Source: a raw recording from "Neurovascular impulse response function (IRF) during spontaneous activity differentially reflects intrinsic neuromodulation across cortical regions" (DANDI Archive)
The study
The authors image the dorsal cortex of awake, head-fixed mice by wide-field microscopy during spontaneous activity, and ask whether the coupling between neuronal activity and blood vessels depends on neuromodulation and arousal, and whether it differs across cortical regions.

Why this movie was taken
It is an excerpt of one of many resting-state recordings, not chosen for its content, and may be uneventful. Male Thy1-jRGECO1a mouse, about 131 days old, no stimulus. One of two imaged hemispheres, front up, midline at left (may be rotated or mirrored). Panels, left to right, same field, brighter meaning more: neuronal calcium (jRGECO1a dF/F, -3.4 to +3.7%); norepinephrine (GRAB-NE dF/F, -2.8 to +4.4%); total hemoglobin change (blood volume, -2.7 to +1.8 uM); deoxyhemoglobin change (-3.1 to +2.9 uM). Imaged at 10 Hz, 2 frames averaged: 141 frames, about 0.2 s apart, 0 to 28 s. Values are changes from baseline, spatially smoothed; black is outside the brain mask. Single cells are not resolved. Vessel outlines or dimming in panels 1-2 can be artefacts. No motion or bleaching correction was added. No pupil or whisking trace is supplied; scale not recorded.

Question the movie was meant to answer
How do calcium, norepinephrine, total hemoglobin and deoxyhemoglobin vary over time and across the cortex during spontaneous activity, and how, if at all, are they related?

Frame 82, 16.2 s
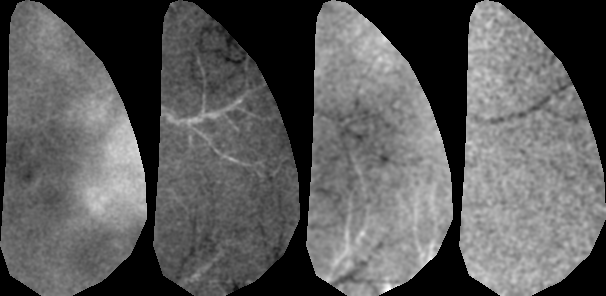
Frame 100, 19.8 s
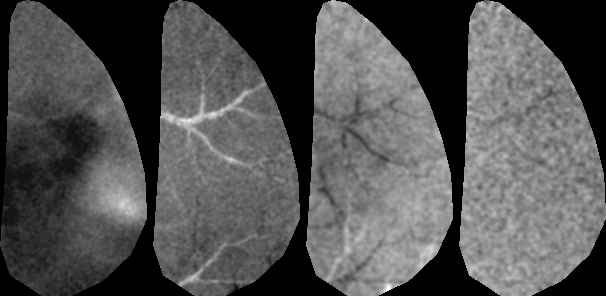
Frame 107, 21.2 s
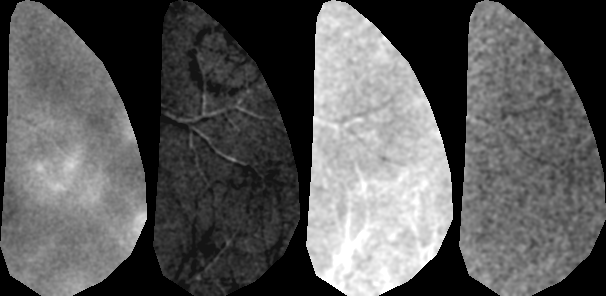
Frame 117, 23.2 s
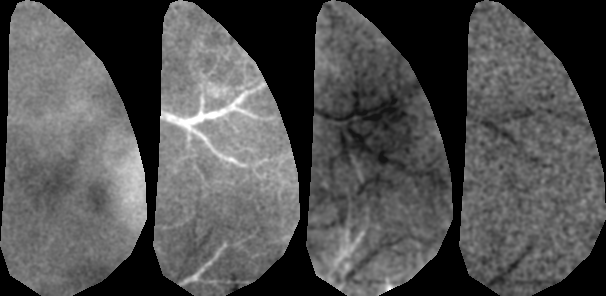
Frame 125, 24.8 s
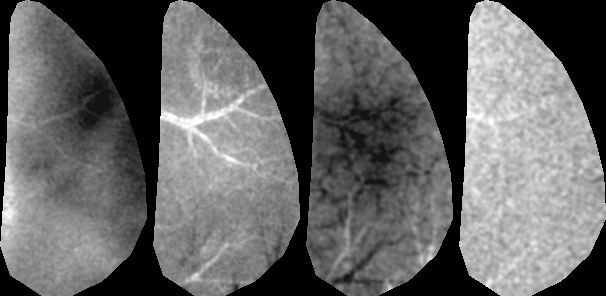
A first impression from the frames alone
Local activity may gain a blood response only when the norepinephrine signal is quiet. Seen: lateral activity at 16 to 17.6 s, while GRAB-NE changed little, was followed by a local total-hemoglobin peak near 17.2 s. Strong posterolateral or lateral activity at 13.6 to 14.4 and 22.4 to 23.2 s came while GRAB-NE was raised or climbing, and lateral blood volume fell with the rest. Inference: noradrenergic tone may mask or override hyperemia. A simple sum of a global swing and an unchanged local response would also fit, because lateral cortex stayed somewhat fuller than central cortex. The 27.8 s burst comes too near the end to test.

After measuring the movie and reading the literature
Local blood responses persist as norepinephrine signal rises
When the norepinephrine signal rose, active cortical patches still usually gained blood relative to the rest of the hemisphere (109 of 143 events), although a hemisphere-wide fall in blood volume often hid this; a modest weakening of the local response is not excluded.

Against the conclusion first. Three needed tests could not be run: a ligand-insensitive sensor, an adrenergic manipulation, and long recordings. In the main movie only 1 of 3 lateral events with rising norepinephrine (NE) signal had a positive local blood response, and across five NE movies from three mice the local gain was somewhat lower at high NE in four.

Does NE decide whether an active patch receives extra blood? The first reader contrasted a lateral episode at 16-17.6 s, quiet in GRAB-NE and followed by filling, with episodes at 13.4 and 22.8 s, when NE rose and blood volume fell. The raw picture is as described. But the whole hemisphere fell too, by 0.40 and 0.67 uM. With that removed, the 22.8 s event shows +0.58 uM, the largest of seven lateral events, against +0.27 uM for the NE-quiet event; 13.4 s is mixed, +0.15 posterolateral and -0.11 lateral.

Counting events over five NE movies, the local response is positive in 109 of 143 with NE rising and 113 of 156 otherwise; for high and rising NE, 42 of 57. Raw blood volume rises in 80 of 143 versus 134 of 156. Events are clustered in time, so these counts are descriptive. 'Only when NE is quiet' is therefore rejected. The raw contrast follows the rise of NE, not its level: at high level raw responses are larger in all five movies.

The gain regression agrees in the main movie (+0.01 per SD, p=0.79), where an injected 20% loss was detected under uniform subtraction. Elsewhere one of five movies shows a gain loss (-0.18, p<0.01), which shrinks to -0.06 (p=0.29) after block regression; that stricter test had adequate power in only three of five. Held-out prediction is lower at high NE in all five under block regression. A modest weakening remains possible.

My reading is mainly additive: local hyperemia rides on a global swing opposed to NE. Its cause is untested. Hemoglobin leads the NE panel by 0.2 s here and the local mirror image is strongest on vessels, so residual absorption may contribute and would make the raw contrast partly circular. The acetylcholine movie lacks the mirror image, which argues against pure artefact.

The dataset abstract already reports NE-linked failure of the calcium response function and rescue by a regression with NE. Linear superposition of local and ongoing blood changes is established for evoked responses under anesthesia (PMC3488699). What remains is a modest extension to spontaneous activity, possibly in the unseen paper.

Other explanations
1) NE modestly weakens local gain, in addition to the global swing (about 25%). For: the adverse results just listed, and lateral boxes positive in only 1 of 3 NE-rising events. Against: event counts 76% versus 72% positive; block-regressed b 0.05-0.14 negative in 4 of 5 and +0.10 in one, none significant. Abolition ('only when NE is quiet') is below 5%: 42 of 57 high-and-rising events were positive. 2) The NE panel partly contains hemoglobin absorption, which would make 'NE rising' partly a relabelled 'HbT falling', and the raw contrast partly circular (about 60% contributes). For: HbT leads NE by 0.2 s, r=-0.75, in the main movie; NE lags of at least 0.6 s have held-out r=-0.05 there; local mirror image stronger on vessels (-0.63 versus -0.27). Against its being everything: ACh movie, same green channel, shows -0.02 to -0.07 locally and a positive global sign; in rec_16124021 GRAB-NE follows calcium and lags of at least 0.6 s predict HbT (r=0.63). 3) Few events and regression to the mean: raw responses are larger at HIGH NE level in 5 of 5 movies, as expected if high NE marks low HbT that then recovers. Contributes.

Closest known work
Nearest opened: PMC3488699 (passages). Anesthetized rodents: whisker-evoked HbT responses vary with ongoing fluctuation by linear superposition; subtraction gives similar responses. Same logic; differs in evoked stimuli, anesthesia and no NE. Left as new: only the same idea in awake spontaneous activity with an NE sensor. Dataset record (opened): same data, NE-linked IRF failure and Ca+NE regression. PMC10352318 (passages): awakening occludes sensory neurovascular coupling in neonatal mice, NE suggested; no NE sensor. PMC10923894 (passages): noradrenergic ablation gave no overall change in functional hyperemia, with attenuated and enhanced clusters; so a modulatory NE effect is reported. PMC11209646 (passages): arousal couples differently to voltage and hemodynamics. PMC11177117 (passages): jRGECO1a/GRAB wide-field method with green-channel hemoglobin correction. PMC7758068 (opened): my search words did not match; only its abstract was read (sleep raises blood volume).

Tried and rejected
36 gain interactions: 3 at p<0.05 (rec_16124038 NE and global HbT; rec_16124004 HbT-residual NE). Repeated with held-out prediction, dNE, block regression: block dNE in rec_16124026 +0.28, opposite direction. Power for an added -20% with raw NE: uniform 4 of 5 NE movies; block 3 of 5 (main p=0.058, rec_16124021 p=0.60), so the block null is weak there; added changes sit on each movie's existing b. In rec_16124021 dNE block power also failed (p=0.15). Could processing create it? The clips are 28-56 s excerpts of long runs, frames are averaged 2-3 at a time, 8-bit display is clipped below 0.4%, and panels are smoothed; none should invent a delayed local response, but excerpting limits event numbers. Mean subtraction forces local signals to sum to zero, so part of the 'local' response may be relative rather than absolute, and it hides any spatially uniform NE effect by construction. Four panels of one field share hemoglobin correction, so NE-HbT mirroring may be processing residue. The tile events share seconds (18-30 distinct seconds per NE movie), so pooled counts are not independent. The 27.8 s burst is too near the end to test.

